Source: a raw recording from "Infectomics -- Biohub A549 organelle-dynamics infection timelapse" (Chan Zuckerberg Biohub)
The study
Live A549 human lung adenocarcinoma cells carrying fluorescent reporters are imaged in 3D over time on Mantis, a correlative label-free and light-sheet microscope. Three conditions were filmed with this marker, 81 fields each: uninfected, dengue virus (MOI 5) and Zika virus (MOI 5).

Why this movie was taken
It is one of many fields from the uninfected control well, B2 (no virus or vehicle added), the comparison for the infected wells. It was not chosen for what it shows and may be uneventful. Left panel: fluorescence, green = CAAX-mScarlet (plasma membrane), magenta = H2B-IFP (nucleus). Right panel: label-free phase of the same field, one plane. 0.260 µm per pixel; 11 frames, 120 min apart, 5 h to 25 h after the other wells were infected (taking the archive's 'hours post perturbation' as the first frame). Fluorescence is a projection that may not span the cells' whole depth, shown with gamma 0.7 and fixed contrast; the brightest parts can saturate. Bleaching, drift and focus are not corrected. Fields of one well can overlap, so they are not independent replicates.

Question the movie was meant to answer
How do the shape, arrangement, number and nuclei of uninfected A549 cells behave over these 20 h, as a baseline for the infected wells?

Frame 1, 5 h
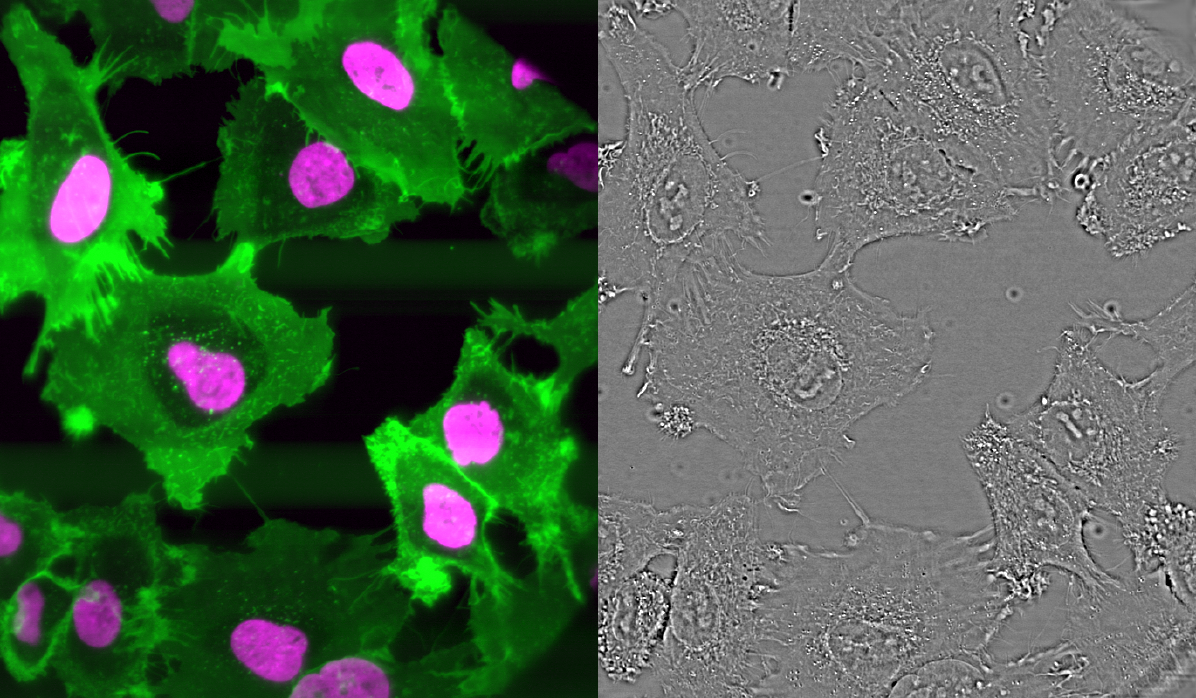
These A549 cells, an adherent line from a human lung adenocarcinoma, are well spread but not yet confluent, so they have bare substrate to move and grow into. CAAX-mScarlet is held in the membrane by a lipid tail and outlines each cell's surface and protrusions, while H2B-IFP sits in nucleosomes and reports nuclear shape and chromatin condensation. A549 cells usually keep loose epithelial contacts, crawl by extending actin-driven protrusions, and double in roughly a day, so 20 h should sample migration, some divisions and crowding. With no virus added, this field gives the background against which infection effects can be judged.

The visible nuclei, about fourteen counting those cut by the edges, all look interphase: their outlines are smooth, their chromatin is uncondensed, and phase shows nucleoli in many of them. The large central cell has an indented, two-lobed nucleus, so irregular nuclei exist without infection. Membrane puncta around that nucleus are probably endosomes or Golgi-derived vesicles, since CAAX proteins also reach internal membranes. Neighbours touch through overlapping margins and finger-like processes, and fine filaments cross the gaps; these could be filopodia or retraction fibres, which one frame cannot separate. Reporter brightness varies between cells, probably reflecting expression and cell thickness.

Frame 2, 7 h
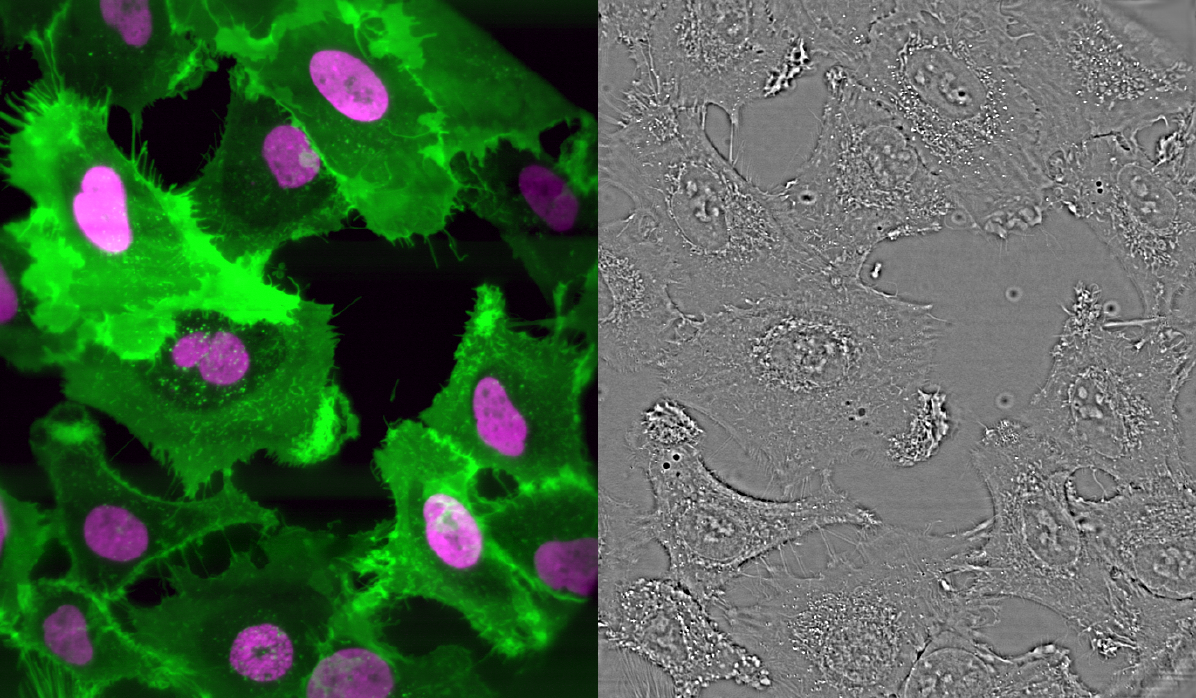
These cells are using their open space mainly by crawling and spreading, while one of them is entering division. The strongly labelled cell above the central one has pushed a broad lamella down over its neighbour, so their margins now overlap widely and the gap between them has closed. CAAX-mScarlet looks brightest there, probably because folded or stacked membranes add up in projection.

The central cell has raised a thick ruffle at its lower free edge, rough in phase too. At lower left, a cell has moved about 20 µm up into free substrate, its nucleus travelling with it, and now has a ruffled leading tip and a second thin arm. Such ruffles usually form where Arp2/3-driven actin lifts membrane that is poorly anchored.

The central nucleus has a sharper cleft between its lobes, but its chromatin is not condensed, so there is no sign of mitosis in it yet. One nucleus at the bottom has become smaller and round, its H2B coarsely granular, with no nucleoli in phase. That is probably prophase; focus alone is unlikely to explain it, because the neighbour pressed beside it still shows sharp nucleoli.

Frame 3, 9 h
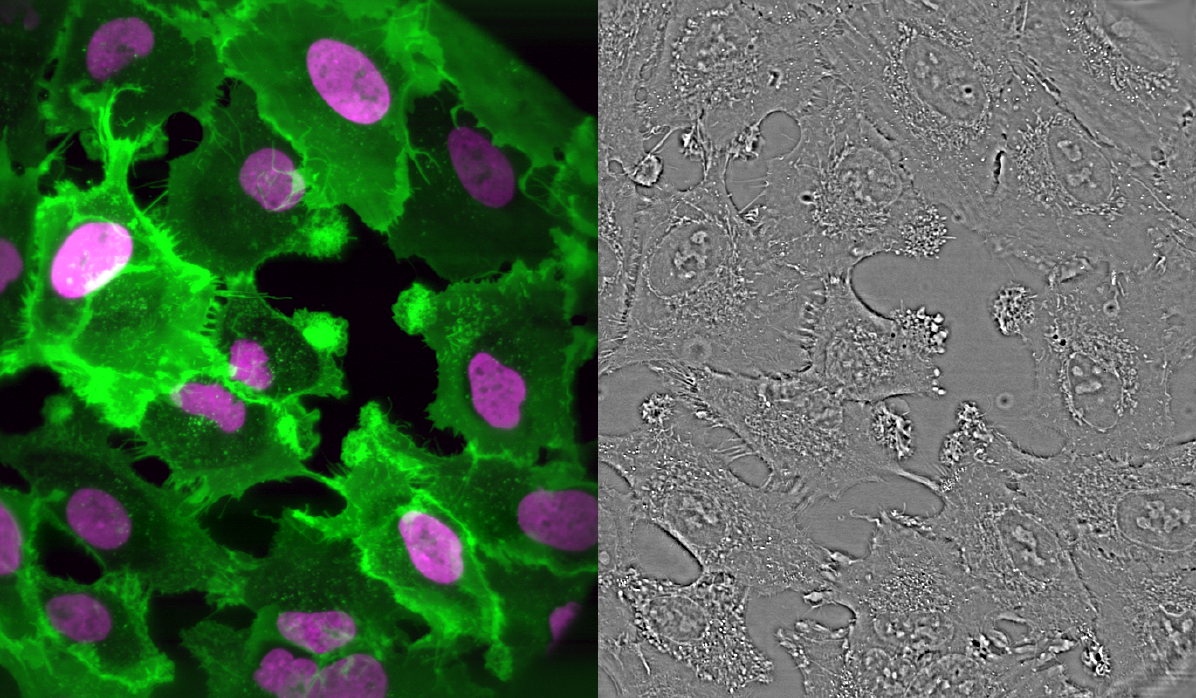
Two cells have probably divided since 7 h. The large central cell is now two smaller ones, each with its own lobed nucleus and perinuclear puncta, separated by a CAAX-mScarlet border. At the bottom, the nucleus with condensing chromatin has been replaced by two irregular nuclei beside the existing neighbour, as expected if that cell was in prophase at 7 h. Irregular, decondensed nuclei suit early G1, when envelopes reform around spreading chromatin. Neither metaphase nor cleavage was caught, so mitosis is inferred. The central case is the weaker, because its chromatin was not condensed two hours ago and its cell could instead have been binucleate and torn apart by traction.

Both central daughters carry ruffles at their outer edges and are already flat, as expected of cells respreading after division. The strongly labelled cell's lamella has drawn back into a finger-fringed contact with the upper daughter. Neighbours, also ruffled, are advancing around the shared gap, which is narrowing through migration as well as added cells.

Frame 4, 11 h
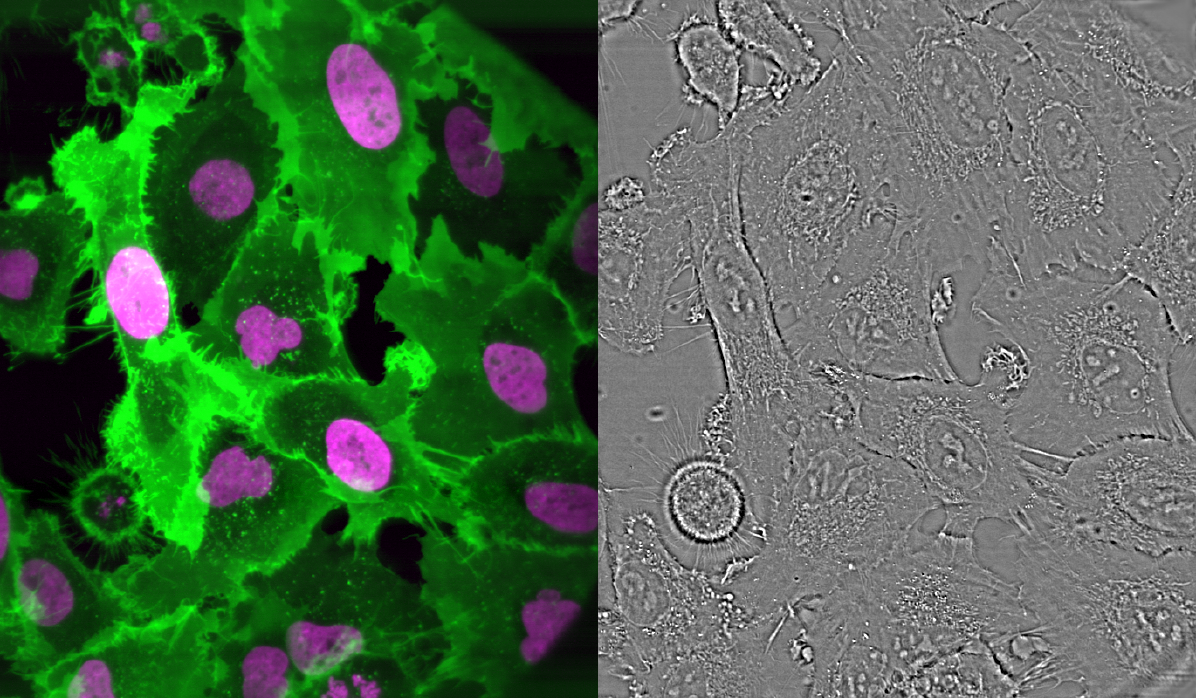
Division and migration are now rearranging the sheet together. At lower left, a cell has rounded into a smooth sphere held by radiating retraction fibres, with only small H2B clumps inside. This is probably mitosis: cortical actomyosin and osmotic pressure round the cell, while the fibres keep its adhesion sites. The smooth surface argues against apoptosis, and much of its chromatin may lie outside the projected depth. At the bottom edge, bright condensed H2B clumps lie where the neighbour of the new pair had its smooth nucleus, so that cell has probably entered mitosis too. At upper left, a spread cell has been replaced by two compact bodies with small, separate H2B masses, probably new daughters, though a dying cell is possible.

The strongly labelled cell has elongated and shifted inward, leaving fibres over newly bare substrate. The ruffled cell below the central gap has advanced about 30 µm with its nucleus between the two central daughters, which have spread and separated, nearly closing the gap.

Both daughters' nuclei remain lobed, so early G1 alone explains their shape less well; inherited irregularity or imperfect segregation is plausible.

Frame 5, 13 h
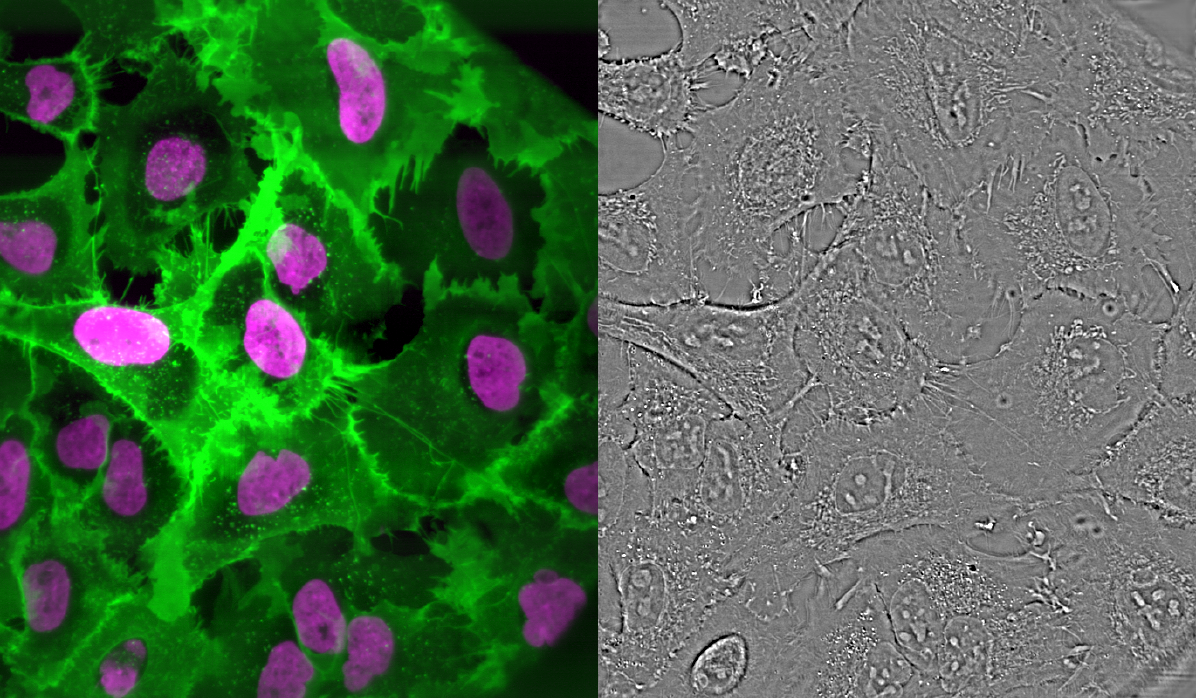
The sheet is filling its free substrate through completed divisions and cell rearrangement. The rounded cell at lower left is gone, and two adjacent spread cells with smooth interphase nuclei occupy its place, supporting mitosis over death. The condensed clumps at the bottom edge are also gone, and an irregular, decondensed nucleus now abuts the earlier pair there, probably one of that cell's daughters. At upper left, at least one compact body has probably respread around a larger, decondensed nucleus, which also favours daughters. The spread cell beside it may be next to divide: its H2B has turned coarsely speckled and phase shows no clear nucleoli.

The strongly labelled cell has turned its long axis, nucleus included, and reaches across formerly bare substrate. The formerly ruffled cell has moved further between the central daughters, trailing probable retraction fibres; a reduced gap persists beside it.

The upper daughter's three-lobed nucleus has become compact with small bumps, while the lower one remains notched. Inherited irregularity therefore need not be fixed: lamina assembly, chromatin expansion and changing cytoskeletal forces could all round a nucleus. Near the lower-left edge, a broad, flat cell now contains a refractile oval with a dented nucleus inside. This is probably its own thickened perinuclear region, though an engulfed cell cannot be excluded; the H2B shows no mitotic chromosomes.

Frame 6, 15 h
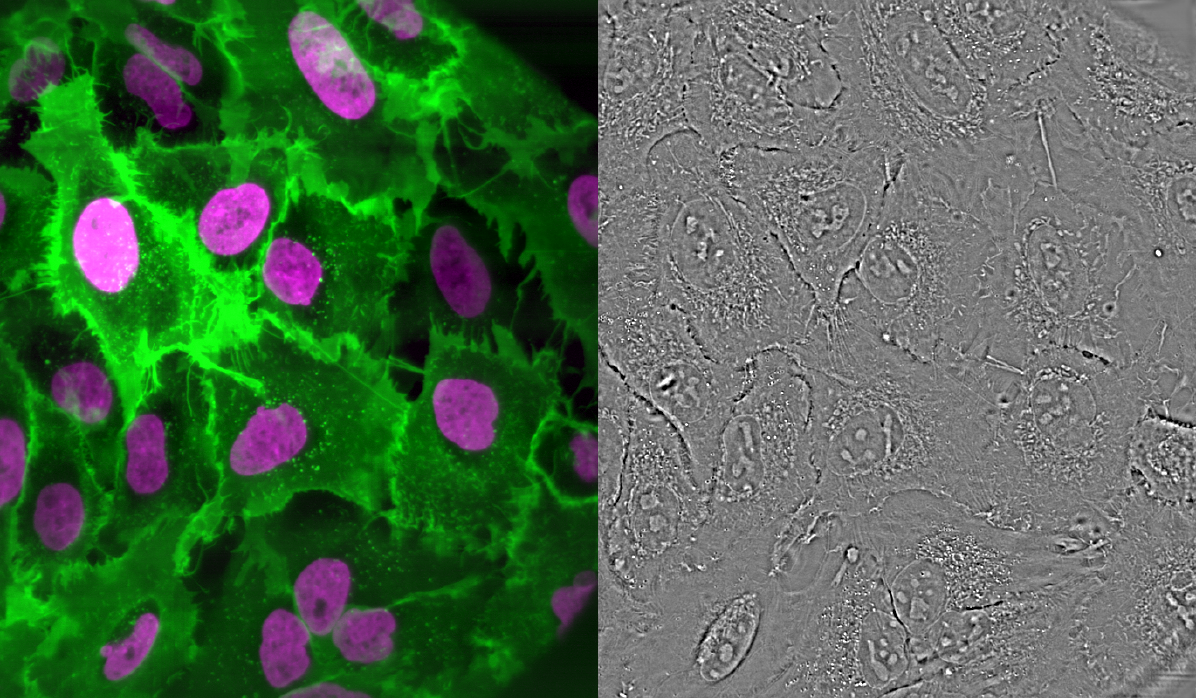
These cells are closing the sheet by exchanging neighbours and by at least one more probable division. At upper left, two elongated nuclei with a CAAX-mScarlet border between them occupy the place of the nucleus whose chromatin was speckled at 13 h. Together they carry about the H2B signal of that one nucleus, as two daughters should, although mitosis itself was not caught.

The strongly labelled cell has swung its long axis and nucleus through roughly a right angle, covering the bare substrate above it, while its lower arm has largely withdrawn. The formerly ruffled cell has travelled past the upper daughter, its nucleus moving about 33 µm, more than its own length. Tapered CAAX-mScarlet processes at their crowded rear junction are probably retraction fibres or a thicker tail still attached, as expected when actomyosin contraction outpaces release of rear adhesions.

The upper daughter has spread across the remaining central gap. Its nucleus is smoother apart from a small bump, and the lower daughter's notch has become shallower, so these lobes are at least partly reversible.

The refractile oval in the broad lower-left cell has lengthened and shows nucleoli, so neither mitosis nor death is likely. Its curved nucleus carries a small rounded bump. Some extra nuclei at the edges may simply be cells moving in.

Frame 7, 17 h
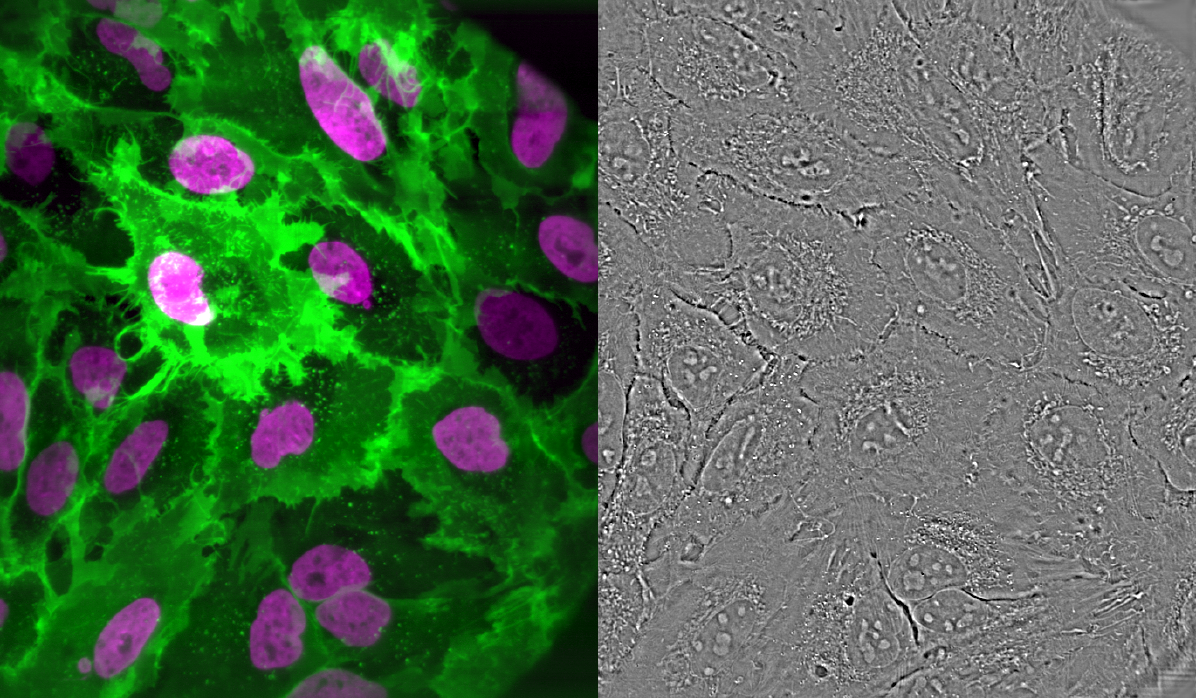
The strongly labelled cell is switching from elongated to broadly spread, without dividing. Its upper arm has drawn back, its nucleus has moved inward with the body, and ruffled lamellae now reach over several neighbours, including part of the upper daughter's nucleus. Fibres on its vacated side are probably retraction fibres. Its nucleus is newly kidney-shaped around a punctate, membrane-rich area, perhaps the Golgi and centrosome region pressing on it. Its intense CAAX-mScarlet partly reflects stacked membrane.

The formerly ruffled cell has kept moving away from the central daughters, whose nuclei each retain a bump. The upper one's is now almost pinched off, as a nuclear bleb or micronucleus would be, so the smoothing at 15 h was incomplete.

In the broad lower-left cell the refractile oval has flattened away, leaving ordinary organelles around one nucleus that has widened from about 160 to 260 µm². That fits the cell's own nuclear region relaxing and argues against death. The bump this nucleus carried at 15 h is now a separate small H2B body beside it, with a faint H2B thread nearby. It is probably a bud or micronucleus; no mitosis was seen there, so missegregation is only one possible origin, but such bodies do arise without infection.

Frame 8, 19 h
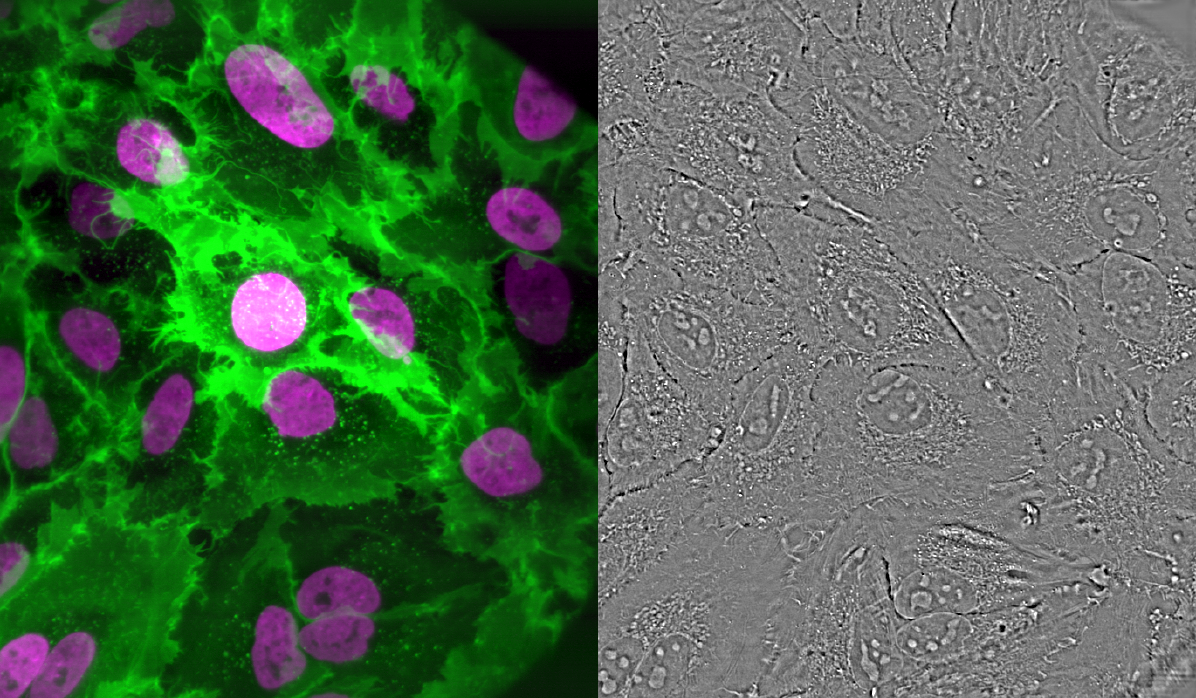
The strongly labelled cell has moved its nucleus about 24 µm toward the upper daughter, roughly a nuclear length, while its rear margin followed about half as far. The nucleus is therefore shifting within the cell as well as with it, probably driven by actomyosin or by microtubule motors. It now lies near where the membrane-rich area was, with CAAX-mScarlet puncta over it, and has changed from kidney-shaped to round while its outline grew from about 285 to 380 µm². The indentation was therefore reversible, consistent with local pressure. Nucleoli remain visible in phase, so the cell is not yet in mitosis, but a large, round nucleus would also suit late G2. Its ruffled margin has extended past the upper daughter.

Cells above it moved the opposite way, so neighbours are still sliding past each other in a nearly closed sheet. Wavy membrane fibres there may be retraction fibres.

The upper daughter's nucleus keeps its small bud, making a persistent bleb or attached micronucleus likelier; the lower daughter's outline has smoothed.

At lower left, two smooth interphase nuclei lie where one was; division or a neighbour's arrival could explain this. Both have large nucleoli in a cell sheet that is already flat, so a very recent division is the less likely. The possible micronucleus there can no longer be traced.

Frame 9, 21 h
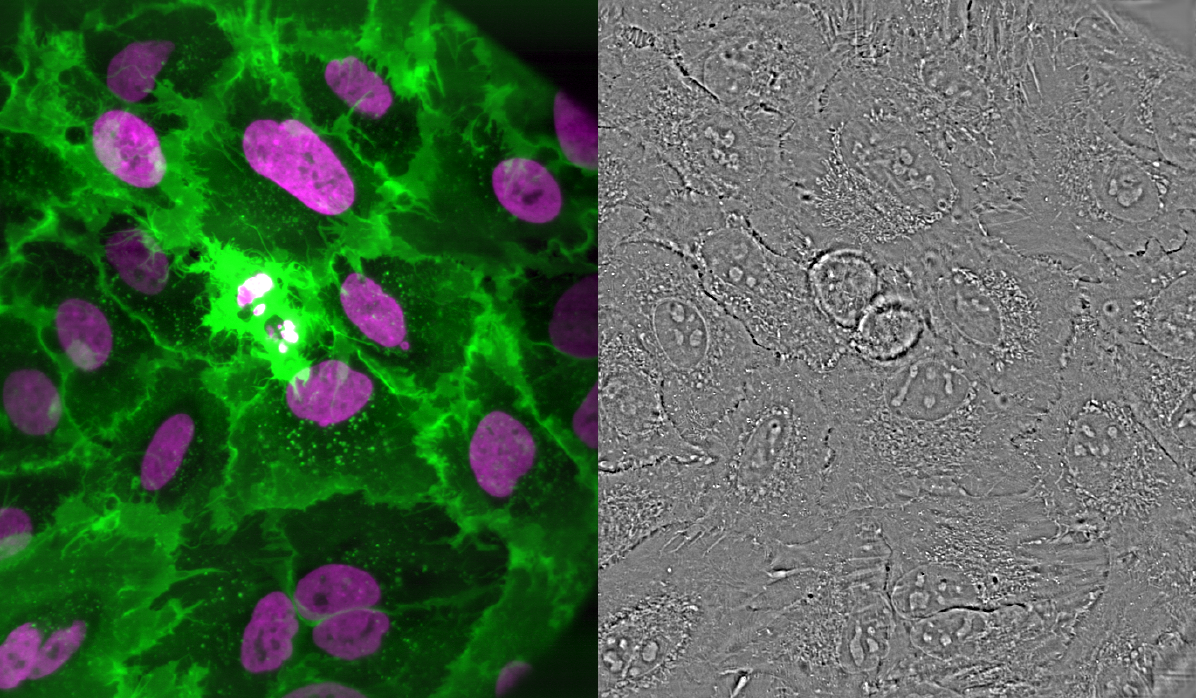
The strongly labelled cell has probably just divided, and its daughters have not yet respread. Its broad body has become two similar, refractile spheres pressed together, each with dense H2B clumps in place of the round nucleus, which fits telophase or cytokinesis. The clumps are uneven, with small separate pieces in both bodies. These could be lagging or missegregated chromosomes, or chromatin partly outside the projected depth. Apoptotic fragmentation remains possible, but similar compact bodies at 11 h were followed by probable respreading, and the smooth paired spheres favour division. The large round nucleus of 19 h, which still had nucleoli, was therefore probably in late G2.

The cell's lamellae have withdrawn from the upper daughter, leaving a fringe of probable retraction fibres that may guide respreading. The large nucleus above has moved toward the vacated area, and neighbours now occupy much of it. The upper daughter's nuclear bud persists, now more clearly separate, favouring an attached micronucleus.

